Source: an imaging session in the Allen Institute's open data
# Inhibitory cells in a novice mouse's visual cortex burst with its jerks and tell look-alike gratings apart

This mouse was supposed to lick when a striped pattern turned. It had not learned to. It sat on its wheel and, several times a minute, gave the wheel a small backward jerk, often with a few licks at the water spout. That habit moved the inhibitory neurons of its primary visual cortex (V1) about twice as much as a change of the whole screen did.

The same neurons nevertheless identified which of four patterns was up almost without error, even separating patterns of the same orientation. Depth organised much of this. Deeper cells gave the large movement bursts and told the patterns apart best. Cells near the surface answered a change more slowly, and many fell quiet after a short walk.

## The cells and the mouse

Cortical inhibitory neurons fall into a few families. In broad terms, parvalbumin (PV) cells restrain the firing of nearby excitatory cells, somatostatin (SST) cells inhibit their dendrites, VIP cells inhibit other inhibitory cells, and neurogliaform cells spread slow inhibition through the top layers. In this 20-week-old male, the calcium indicator jGCaMP8s was targeted to all inhibitory neurons. The families cannot be told apart here, so every assignment of a cell type below is a guess.

A column of V1 about 400 µm wide was imaged at eight depths, about 11 times a second, for an hour. The deepest plane was set aside because its focus appeared to jump back and forth. That leaves 500 cell bodies, after removing possible double counts. "Shallow" means the 210 cells at 40–116 µm, in layer 1 and the top of layer 2/3. "Deep" means the 162 cells at 238–268 µm, in lower layer 2/3. Activity is given as ΔF/F, the percentage rise in fluorescence over a cell's baseline.

In the published protocol for this first stage of change-detection training, a stationary grating fills the screen without a break (Garrett et al., 2020, eLife). Here it turned by 90° on 324 occasions, typically 9 s apart. A lick within a second earned water, and a premature lick postponed the change. The mouse licked after 23 of 296 test changes (8%) and after 8 of 43 sham changes (19%), so its successes were probably luck. The other 28 changes came with a free drop, and every drop drew a lick, with a median delay of 0.25 s.

The mouse walked for only about 5% of the hour. Its usual movement was the jerk, which rolled the wheel back about 7 mm and lasted about a second. There were 344 unrewarded jerks, and 94% of unrewarded lick bouts came with one. Lick bouts most often recurred after 4 to 5 s. It looks like a mouse checking the spout on its own schedule.

## A small jerk outweighs a change of the whole screen

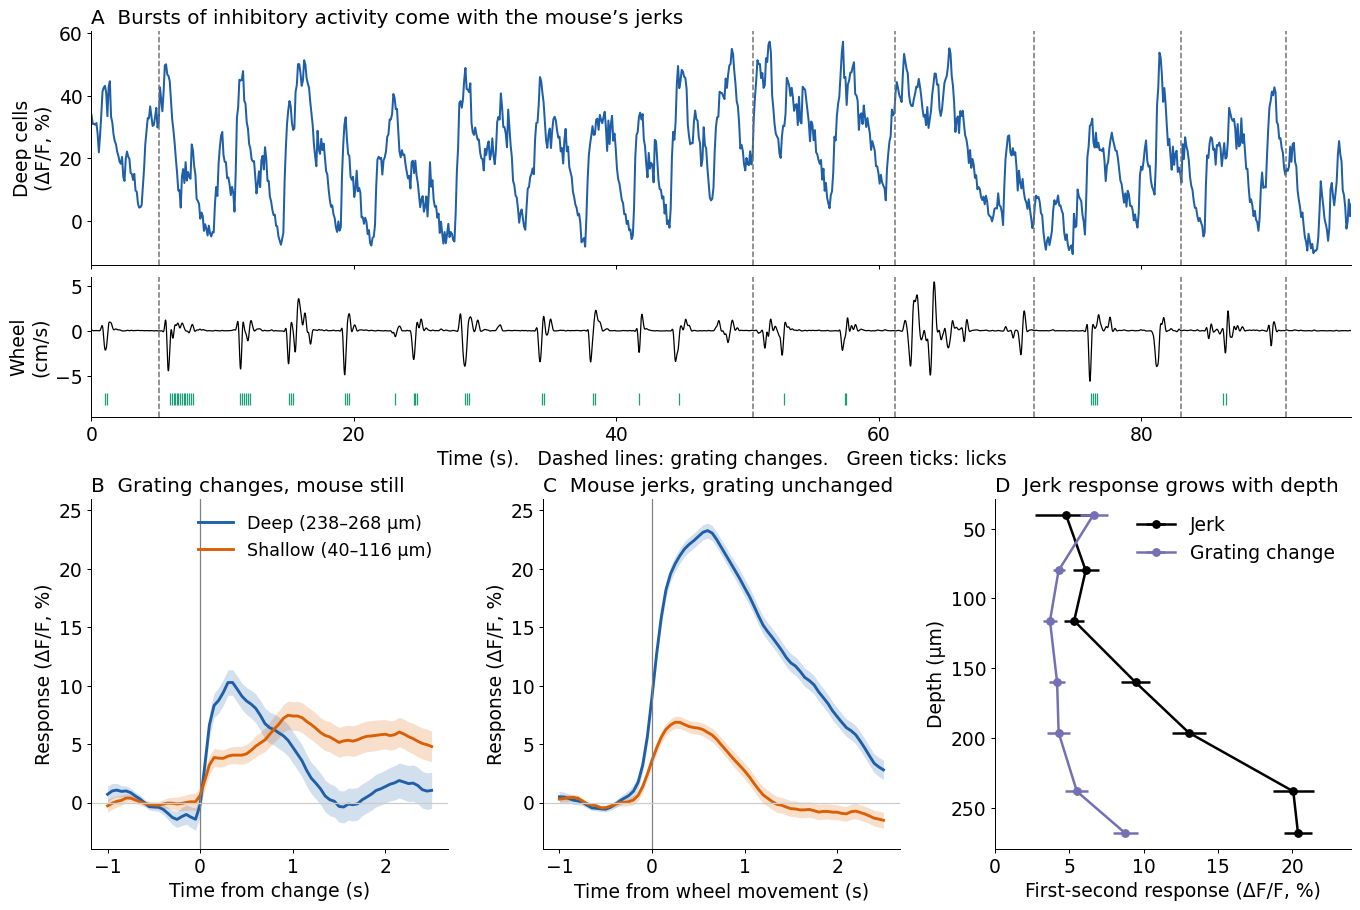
Across 240 jerks well clear of any change or reward, 410 of the 500 cells (82%) were reliably activated, meaning more than at randomly shifted times. The average cell rose by 11.6% in the first second. Across 116 grating changes during which the mouse kept still, 287 cells (57%) were activated and the average rise was 5.4%. Panel A shows a stretch of frequent jerking; shading around curves is the standard error.

The excess came from below the top layers. A jerk raised deep cells by 20% and shallow cells by 5%, while a grating change raised them by 7% and 5% (panel D). Among deep cells, 96% joined the jerk burst.

The burst's size was unrelated to the speed of the jerk over a threefold range (correlation 0.02), and even the faintest twitches brought about two-thirds as much. Licking added little. Jerks with and without licks gave rises of 12.6% and 10.1%, and ranked the cells in nearly the same order (correlation 0.97).

Movement of the brain under the microscope is an unlikely cause. The burst outlasted the jerk, and uncorrected fluorescence rose in 97% of cells, whereas a shift of focus should brighten some and dim others. The surrounding mesh of inhibitory fibres, the neuropil, brightened too, and the burst survived its subtraction. A minority of 39 cells, mostly shallow, seemed to dip, but fewer than half did so before that subtraction.

The wheel did not have to move. Of 560 abrupt deep-cell bursts unrelated to a grating change, 207 came with no appreciable wheel movement or lick. Their pattern across cells resembled the jerk response (correlation 0.70) more than the visual response, partly because they were detected in deep cells. From the first third of the hour to the last, jerks fell from 148 to 72 while these quiet bursts rose from 37 to 97, largely because the mouse spent nearly twice as long still.

The likeliest reading is that jerk and burst share a cause, a brief pulse of arousal or motor drive that does not always reach the paws. Cholinergic and noradrenergic axons in cortex follow such fluctuations (Reimer et al., 2016, Nature Communications). Eye movements are a serious alternative, because they shift the image and also send V1 a non-visual signal through the thalamus (Miura and Scanziani, 2022, Nature). The burst was the same size for both stripe orientations, 11.6% and 11.7%, which argues against a simple sideways slip of the image. No eye record was available to settle it.

In a large survey of excitatory cells, spontaneous fidgets activated 26% and depressed 21%, with similar proportions in every layer (Ramadan et al., 2022, eNeuro). The inhibitory response here was more widespread and steeply graded in depth, although the movements and criteria differ.

## A change arrives as a fast deep wave and a slow shallow one

The population response to a change reached half its height within one imaging frame, about 0.1 s. Deep cells then peaked at 0.35 s and were back at baseline by 1.5 s. Shallow cells made a small early step and climbed to a later peak at about 1 s (panel B above). Between 1.2 and 2.5 s after unrewarded changes, 63% of shallow cells were still raised and 5% were lowered. Among deep cells, 28% were raised and 19% had fallen below baseline.

The fast wave is what PV and SST cells driven by local excitatory neurons would be expected to produce. The slow wave could reflect feedback to layer 1, or the release of shallow cells as deep inhibition subsides. Slower calcium handling in shallow cells is not the whole explanation, since the same population peaked within about 0.3 s after a jerk.

The early response was the same on misses and on the few, probably lucky, hits (0.23 and 0.24 standard deviations of a cell's activity). It did not fade over the hour, even as hits fell from 14 in the first third to 2 in the last. A movement began after about a quarter of real and sham changes alike. The change reached V1, and the mouse showed little sign of using it.

Water added little. Beyond what the change and the movement predicted, at most 7% of cells rose in the second after a reward. Most VIP cells across the cortex respond to reinforcement in mice learning an auditory task (Szadai et al., 2022, eLife). No comparably broad signal stood out in this mixed population, though reward, change and jerk always came close together.

## The cells separate gratings of the same orientation

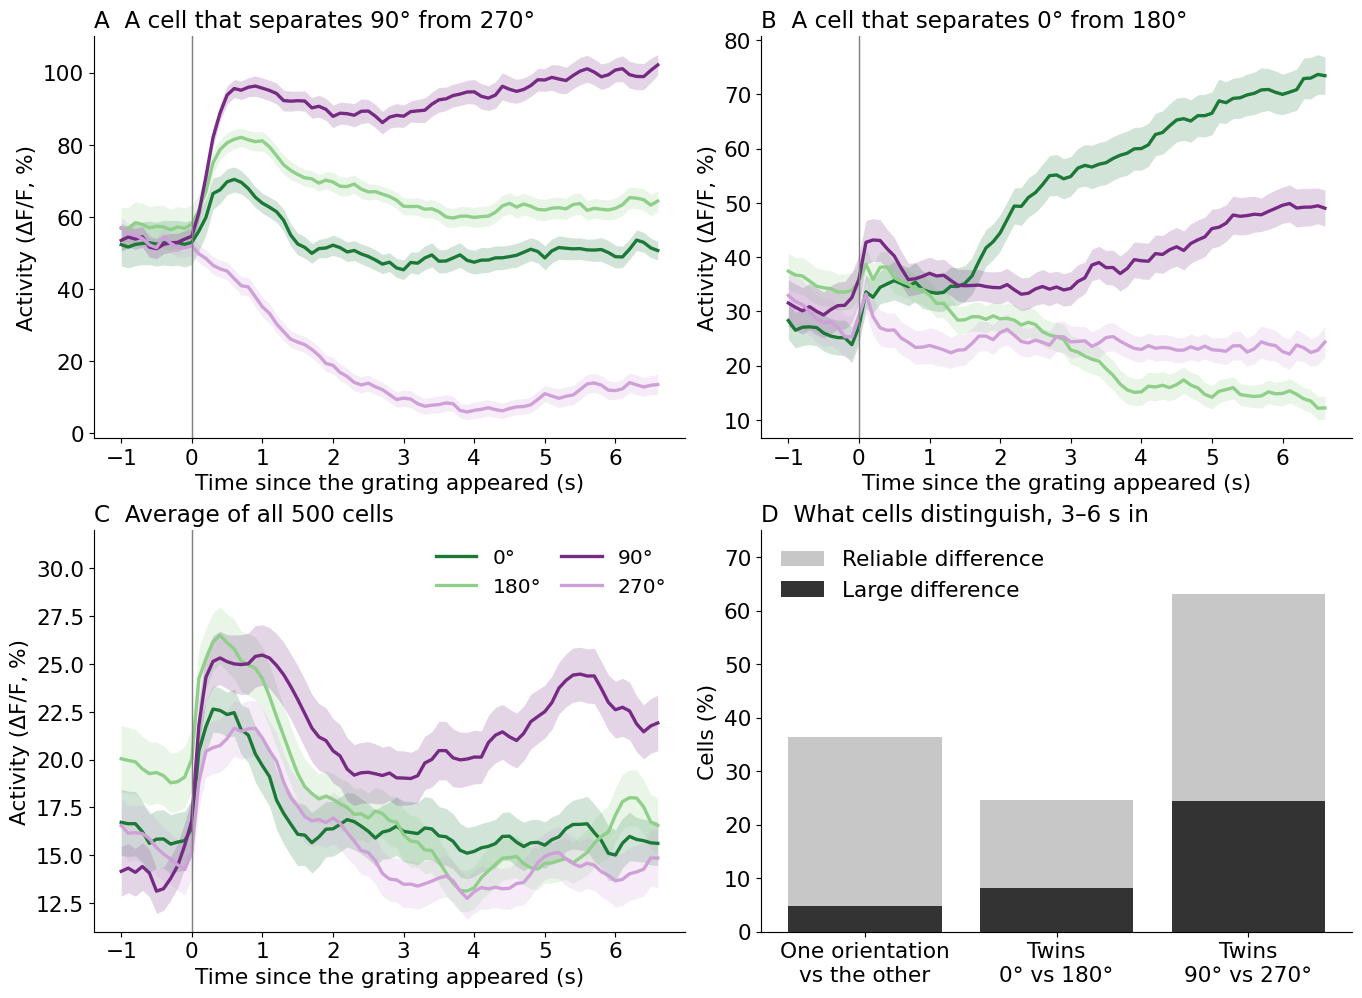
The grating took four angles: 0°, 90°, 180° and 270°. These form two pairs of twins. A stationary grating turned through 180° has the same orientation as before, and can differ only in where its light and dark bars fall. A cell that signalled orientation alone would treat twins alike.

Most cells did not. From 3 to 6 s after a change, 352 cells (70%) separated at least one pair of twins. The 90° and 270° gratings were distinguished by 63% of cells, and 0° and 180° by a quarter to a third, depending on the test. The two orientations, each averaged over its twins, were distinguished by 36%. Large differences, above half a standard deviation of the cell's activity, occurred in 24%, 8% and 5% of cells respectively (panel D). Panels A and B show two of the strongest cases. Large twin differences were found in 40% of deep cells and 16% of shallow ones.

In this window, the population pattern for an orientation did not carry over between twins. A readout taught to tell one grating from a perpendicular one scored 41% on their twins, where guessing gives 50%.

The preferences were also lopsided. Of the 315 cells that separated 90° from 270°, 276 favoured 90°. The whole population sat at 22% under that grating and at 14–16% under the other three (panel C). The neuropil favoured 90° almost everywhere, so this bias belonged to the whole patch of cortex.

The preferences repeated between the two halves of the session (correlations across cells of 0.66 and 0.82 for the two pairs). The 90° bias remained, somewhat smaller, when the mouse was still. Stray screen light or neuropil cannot account for the whole effect: all 39 cells that favoured 270° sat in neuropil that favoured 90°, and 34 of them kept their preference in uncorrected fluorescence.

Nor did the signal wear off. In strongly selective cells, the gap between twins grew from 8 percentage points in the first second to 22 in the sixth. Much of that growth is probably calcium accumulating, because estimated firing showed an onset peak followed by a roughly steady gap.

The probable mechanism is position. In the published protocol each bar is about 12° wide, and a 400 µm patch of V1 views only a small part of the screen. Its cells may thus all face much the same bar or edge. PV cells are known to connect densely with their excitatory neighbours, most strongly with those that respond like themselves (Znamenskiy et al., 2024, Neuron). Pooling over neighbours would blur orientation, which varies from cell to cell in mice, while preserving whatever the neighbours share, such as a light or dark region. This remains an inference, since neither the displayed images nor the cells' receptive fields were available.

## Fifty cells name the grating, and ten report a jerk

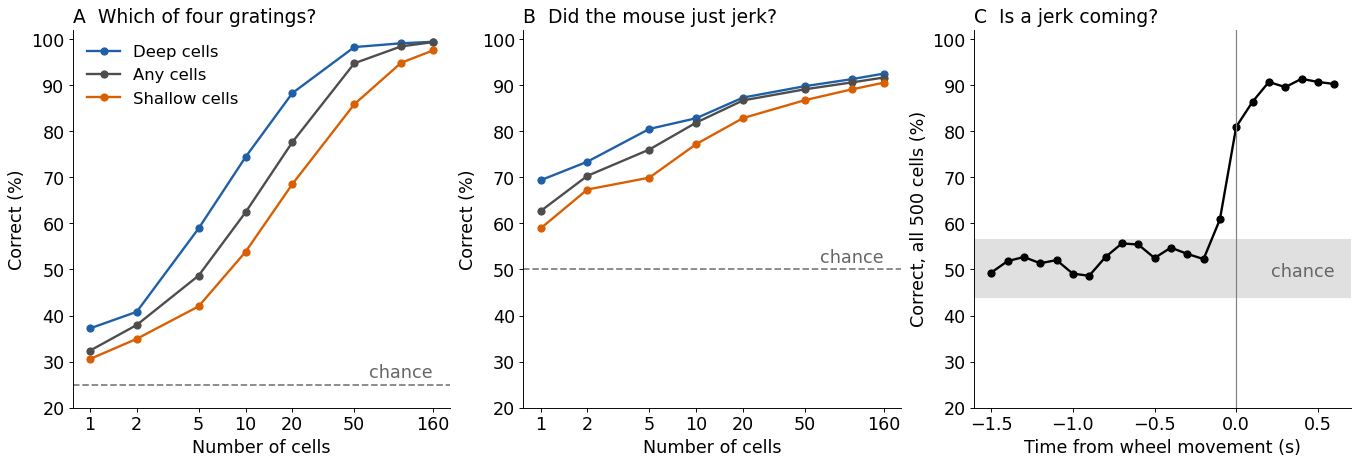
On trials it had not been trained on, a linear readout of all 500 cells named the grating in 323 of 324 presentations, using activity 3 to 6 s after the change. It was right on all 48 presentations that could be tested at 12 to 15 s. It was 94% correct within the first half second, although the previous grating alone gives 50%, because orientations alternated. The neuropil also scored over 90% at 3 to 6 s, so the information pervades the local inhibitory network.

Few cells were needed (panel A). With chance at 25%, ten random cells gave 62%, twenty gave 78% and fifty gave 95%. Twenty deep cells reached 88%, against 69% for twenty shallow ones.

The jerk was easier to read from a handful of cells and harder to read perfectly (panel B). Against matched still moments, with chance at 50%, one deep cell gave 69% on average and ten random cells gave 82%. All 500 reached only 93%. This fits one signal shared by nearly all cells, so that extra cells mostly repeat it. The grating, by contrast, is written in differences between cells, so each added cell helps.

The two signals largely add. Selective cells sat at 26% under their preferred twin and 5% under the other, and a jerk lifted them by a further 18 and 14 points. The burst raises activity while leaving the preference in place.

## The cells give almost no warning of an action

Activity might be expected to build towards each self-timed act. These cells showed no such ramp. Compared with moments when the mouse had been still equally long and stayed still, the population predicted a jerk at about 52% from 1.5 to 0.2 s beforehand, within the range of chance (panel C above). Prediction reached 61% at 0.1 s before the wheel moved and 81% at the moment it did.

The burst therefore began about 0.1 s ahead of the wheel, and about a third of a second ahead of the first lick. That lead is one imaging frame, and muscles tense before a wheel turns, so it does not show that V1 leads the body. These cells probably receive word of an action that is decided elsewhere.

## Late in the hour, a few steps quiet the shallow cells

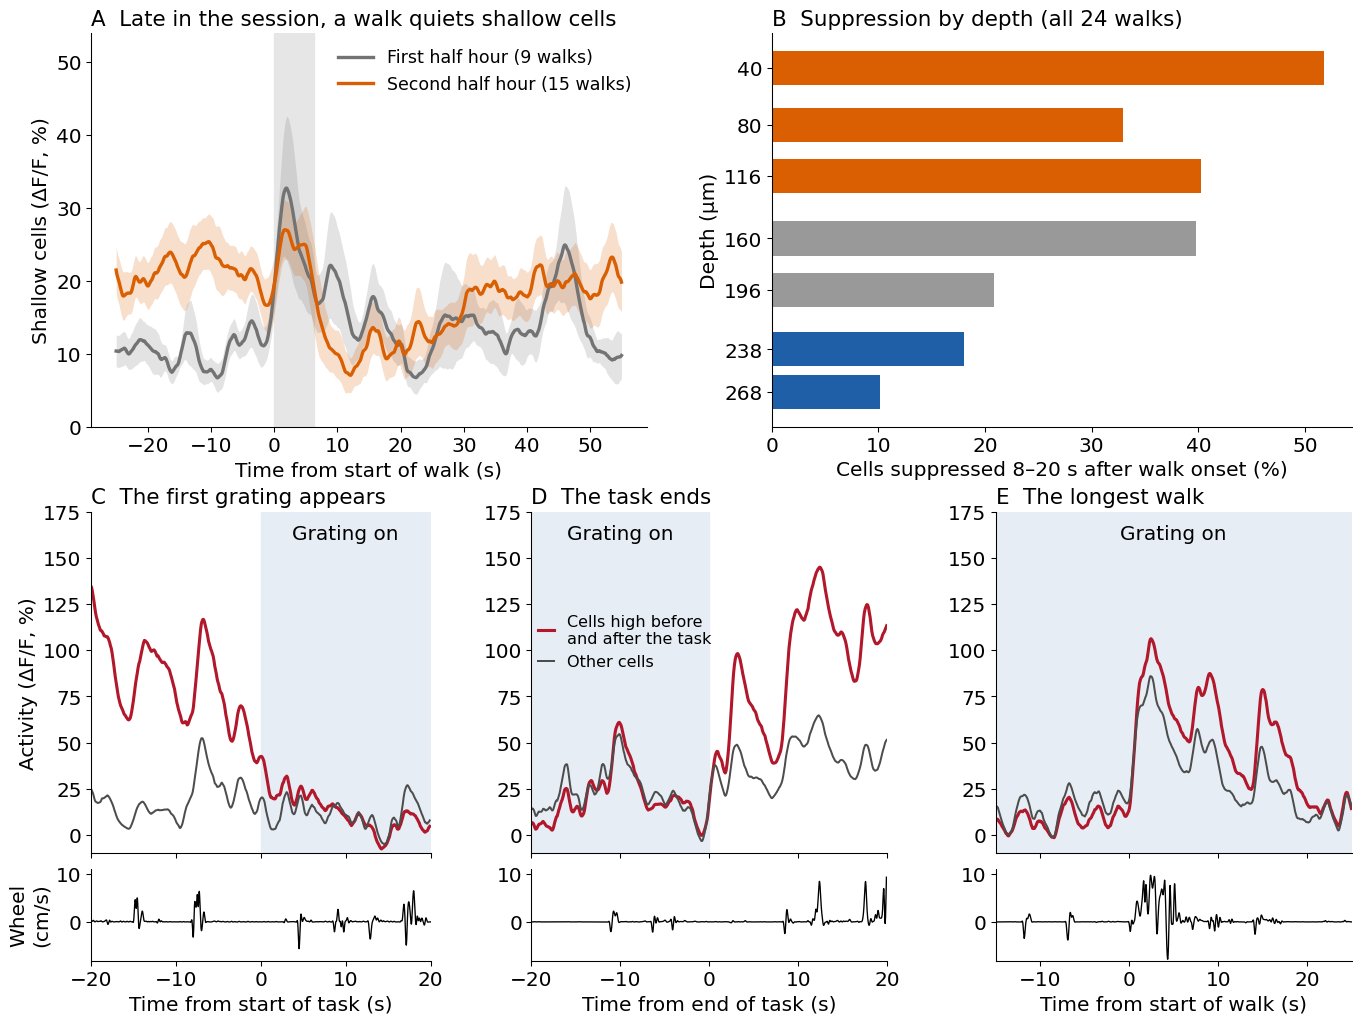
Walks were tiny. The 24 that followed at least 40 s without another typically lasted about 6 s and covered about 5 cm. Walking activated most cells, but between 8 and 20 s after it began, 152 cells (30%) had dropped below their earlier level. They included about half of the cells at 40 µm and only 10% of those at 268 µm (panel B). Shallow activity recovered about 30 s after the walk began. Another 97 cells, mostly deeper, stayed raised, although the mouse also fidgeted more in this period.

The suppression belonged to the second half of the session (panel A, where the grey band marks a typical walk). Then, shallow activity fell after nearly all 15 walks, from 21% to 10% on average. In the first half it fell after fewer than half of the 9 walks, and it started from about 10%, already where the later walks left it. The drop was present in moments without movement. It was also much larger in the suppressed cell bodies than around them, 5.7% of raw fluorescence against 1.0%, which argues against a general dimming of the tissue.

One guess is that shallow activity builds as the mouse grows drowsy, and that a walk rouses the animal and resets it. Inhibitory subtypes in V1 are known to differ in whether they prefer aroused or quiet states, and neurogliaform cells are mixed in this respect (Bugeon et al., 2022, Nature). Without a pupil record, drowsiness is unconfirmed. The measured point is that shallow activity in a motionless mouse depended on whether it had recently walked.

## A quarter of the cells were far more active outside the task

The recording includes about 20 s before the first grating and 20 s after the last, when the screen was presumably blank. About 30% of cells in the opening period, and over half in the closing one, were more active than in 95% of equally long stretches of the task. The 121 cells (24%) that passed in both averaged 80% before the task and 93% after it, against 16% during it (panels C and D). The other cells also doubled their ΔF/F at the end.

The opening period predicted the closing one. Cells picked from the opening alone rose from 21% to 54% within seconds of the task ending, while the wheel was still; the rest rose from 23% to 33%. The 121 made up 29% of shallow cells and 15% of deep ones, and their response to a change was of the slow kind, peaking near 1 s. Fewer than 20 were among the cells suppressed after walks.

Vigorous movement could lift these cells even with the grating on. A typical walk brought them to about 35%, but the three longest held them near 75%, with peaks of about 100% or more (panel E).

VIP cells are the natural candidates. They are known to be active during locomotion and suppressed by high-contrast gratings, with SST cells showing the opposite contrast preference and inhibiting them (Millman et al., 2020, eLife). If so, the ever-present grating keeps a disinhibitory pathway turned down for most of the hour. Arousal could explain part of the difference, however. The mouse took a few steps in both short periods, and activity was already falling before the first grating.

## What this session adds

In one mouse that was not performing the task, the inhibitory cells of V1 carried more visual detail than the task requires. Deep cells combined a lasting signal for the particular grating with a brief burst that accompanied the animal's own actions. Shallow cells followed slower conditions, such as the time since the last walk. Whether training changes the balance between the movement burst and the visual response can only be learned from later sessions.

